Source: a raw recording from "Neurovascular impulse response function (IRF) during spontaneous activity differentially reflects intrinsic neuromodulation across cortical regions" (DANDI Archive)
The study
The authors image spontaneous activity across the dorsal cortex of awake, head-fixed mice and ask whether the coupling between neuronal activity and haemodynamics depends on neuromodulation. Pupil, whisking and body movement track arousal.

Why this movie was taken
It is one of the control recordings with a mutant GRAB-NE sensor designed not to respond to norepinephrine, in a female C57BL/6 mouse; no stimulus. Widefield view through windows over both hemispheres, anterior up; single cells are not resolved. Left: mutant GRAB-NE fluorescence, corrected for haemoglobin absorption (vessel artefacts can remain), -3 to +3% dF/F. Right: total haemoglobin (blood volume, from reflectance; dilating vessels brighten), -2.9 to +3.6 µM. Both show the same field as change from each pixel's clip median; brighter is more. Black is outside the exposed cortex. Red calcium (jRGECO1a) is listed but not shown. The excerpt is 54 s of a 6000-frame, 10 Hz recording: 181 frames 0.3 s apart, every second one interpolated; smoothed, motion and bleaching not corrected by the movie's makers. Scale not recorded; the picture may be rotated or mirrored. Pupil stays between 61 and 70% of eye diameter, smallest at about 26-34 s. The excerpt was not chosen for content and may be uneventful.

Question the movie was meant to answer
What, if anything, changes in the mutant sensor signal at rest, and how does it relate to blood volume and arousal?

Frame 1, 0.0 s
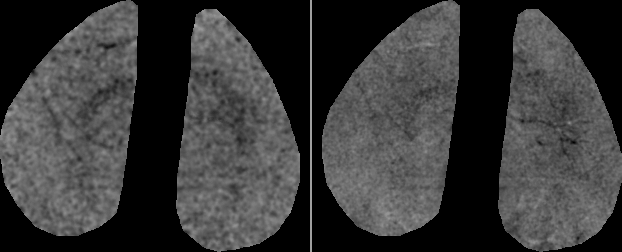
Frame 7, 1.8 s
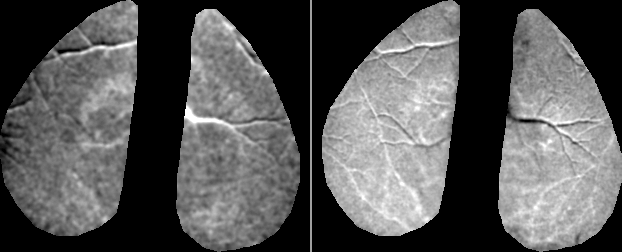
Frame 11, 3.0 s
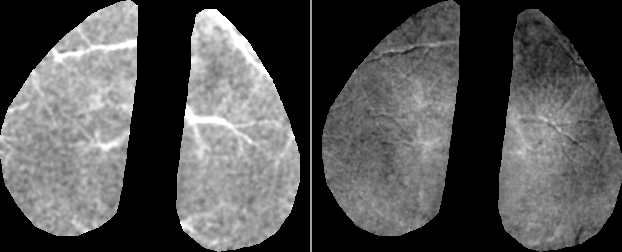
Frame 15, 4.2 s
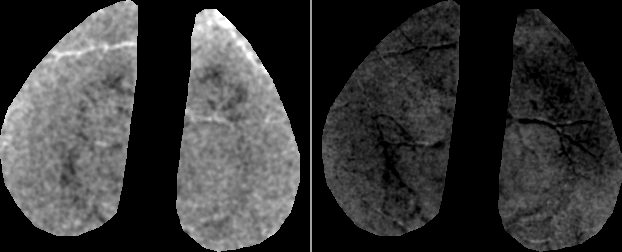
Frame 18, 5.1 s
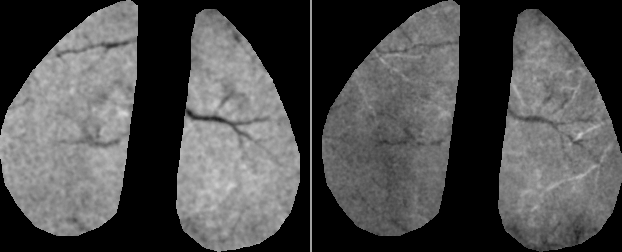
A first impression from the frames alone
The sign of sensor-blood coupling is mapped onto the cortex. Seen: the sensor's medial arc brightens with local filling (19.8, 35.4, 41.4 s) and dims with emptying (4.2, 36.9, 42.3 s), while lateral and anterior tissue does the opposite. One uniform correction coefficient cannot give both signs. At 41.4 s medial tissue fills in both hemispheres but the arc is strong in only one, and at 44.4 s it stays bright in one hemisphere as its blood falls, so blood gain alone does not set it. Inference: either the correction pathlength varies by region, or the arc carries real local metabolic (flavin) signal. Unequal sensor expression between hemispheres is also possible.

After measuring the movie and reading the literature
Blood correction leaves edge-to-centre pattern in sensor
A sensor built to ignore norepinephrine still changes with blood volume in opposite directions in the middle and at the edge of the cortical windows, in a fixed map seen in two mice that is best explained, though not yet proved, by a blood correction that does not fit every place equally.

What could not be tested comes first. The raw fluorescence and reflectance, oxygenated and deoxygenated haemoglobin separately, brightness maps and 10 Hz timing were not available, so the cause below is inferred.

A sensor that cannot bind norepinephrine should be flat once blood absorption is removed. It is not. When blood volume rises, the inner cortex brightens relative to the rim, which dims. The rim is negative in 8 of 8 mutant hemisphere-clips and the inner zone positive in 7 of 8, from only two mice. In the main clip the slopes are +0.22 and -0.58 %dF/F per uM. The map repeats between halves (0.93) and between runs (0.98-0.99).

The first reader was right that a single coefficient fails: one uniform extra term removes 5-17% of structured variance, a map from another run 30-45%. The reader's second argument, that blood gain cannot set the arc, is not supported. Coefficients from the other run predict arc minus rim out of sample with R2 0.89-0.95 in 4 of 4 clips, and come close at 41.4 and 44.4 s. At 45.0 s the whole field brightened. Some frames fit less well (1.8 s and 45.6 s).

The best reading is a place-dependent error of the haemoglobin correction, about 80%. The contrast follows local blood at 0.96-0.99 with no detectable lag at 0.6 s sampling. A paper on a similar instrument describes space-invariant constants, assumed pathlengths and uneven depth sampling under curved glass.

Several results limit this. Edge distance explains 49-72% of the map, and not its interior; what it leaves is shared between mice (0.29-0.72) and mirrored hemispheres (0.24-0.54), so window curvature alone is not enough. A fixed light pattern, expression or true anatomy may add. One clip, 721, keeps a residual correlated with blood (0.55). Edge dependence also appears in shifted data. Over half of structured variance stays unexplained, and my brightness proxy failed. A tissue signal exactly proportional to blood cannot be excluded, about 12%.

The two responsive-sensor clips show no sign split, being negative in all four hemispheres, but are less negative inside. Whether this residual affects norepinephrine maps is untested.

The source paper was not found in open PMC. Spatially uneven blood artefacts in inert fluorophores are known; only the specific two-sign map in these two mice is left. Decisive test: fit the correction per pixel in raw channels and compare it with brightness and focal height. Verdict: real pattern, probable correction artefact, useful as a caution.

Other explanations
1. Real tissue fluorescence (flavin or oxygen-linked) proportional to local blood volume: about 12%. For: map component shared between mice and mirrored hemispheres after removing edge distance; 721 keeps a positive residual with HbT after out-of-run prediction (0.55 at zero lag, 0.42 one sample earlier). Against: no clear lead in the main contrast at 0.6 s sampling, residual shows no consistent lead in the other 3 clips. A zero-lag signal proportional to HbT cannot be separated from a correction error here.
2. Unequal expression or illumination as contributor: about 35% (not exclusive). For: hemispheres differ (main coefficient 0.35 L, 0.29 R), and same-side left similarity between mice (0.72) exceeds mirrored similarity within a clip (0.24-0.54), as a rig-fixed pattern would. Against: weak relation to the noise proxy (Spearman -0.07 to 0.25), but vessels dominate that proxy, so it excludes nothing.
3. HbO/HbR error: a form of the favoured explanation, not testable from HbT alone.
4. Motion or focus shifts: present in vessel-shaped residuals, whose map barely matches the coefficient map (r 0.08-0.12). Minor for the arc, about 10%.
5. Noise, display scaling or chance: about 2%; rejected by split-half, cross-run and shift tests.

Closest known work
Nearest: PMC11177117 (opened in passages). Same: similar instrument (GRAB plus jRGECO1a, 525/625 nm, split curved glass), haemoglobin correction with assumed pathlengths, warning of uneven signal and depth sampling. Differs: no map of residual sign or coefficient in the passages read.
PMC12119086 (opened in passages): inert GFP changes differ across cortex and depth, rising at locomotion and falling with gratings in V1; recommends separate calibrations by region. Differs: no post-correction sign map of spontaneous activity.
PMC5003860 (opened in passages): modified Beer-Lambert method, estimated pathlength, unknown geometric factors. Differs: no regional sign map in passages read.
Valley et al. 2020, cited in PMC12119086, was not found or opened; lead only.
Left as new: only the specific two-sign residual map, for 2 mutant mice of this dataset.

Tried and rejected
Noise proxy for baseline brightness: vessel-dominated, inconclusive. Edge dependence as proof of optics: rejected, since shifted data reach 0.59-0.79 and a shared non-edge component exists. Largest structured component: matches the map in 3 of 4 clips (0.83-0.97); in 717 it is vessels (0.17). In-sample removal of the arc mode (4-7% left) replaced by the out-of-run figure (5-11%). Processing: interpolation, 0.8-1.5 px smoothing, median subtraction and one display scale per panel cannot give opposite signs in two zones; smoothing at the mask border may change rim amplitude, and my 3 px smoothing blurs vessels. The makers' excerpting is 54 s per run; the haemoglobin correction applied before the movie can produce the pattern and is the favoured cause.

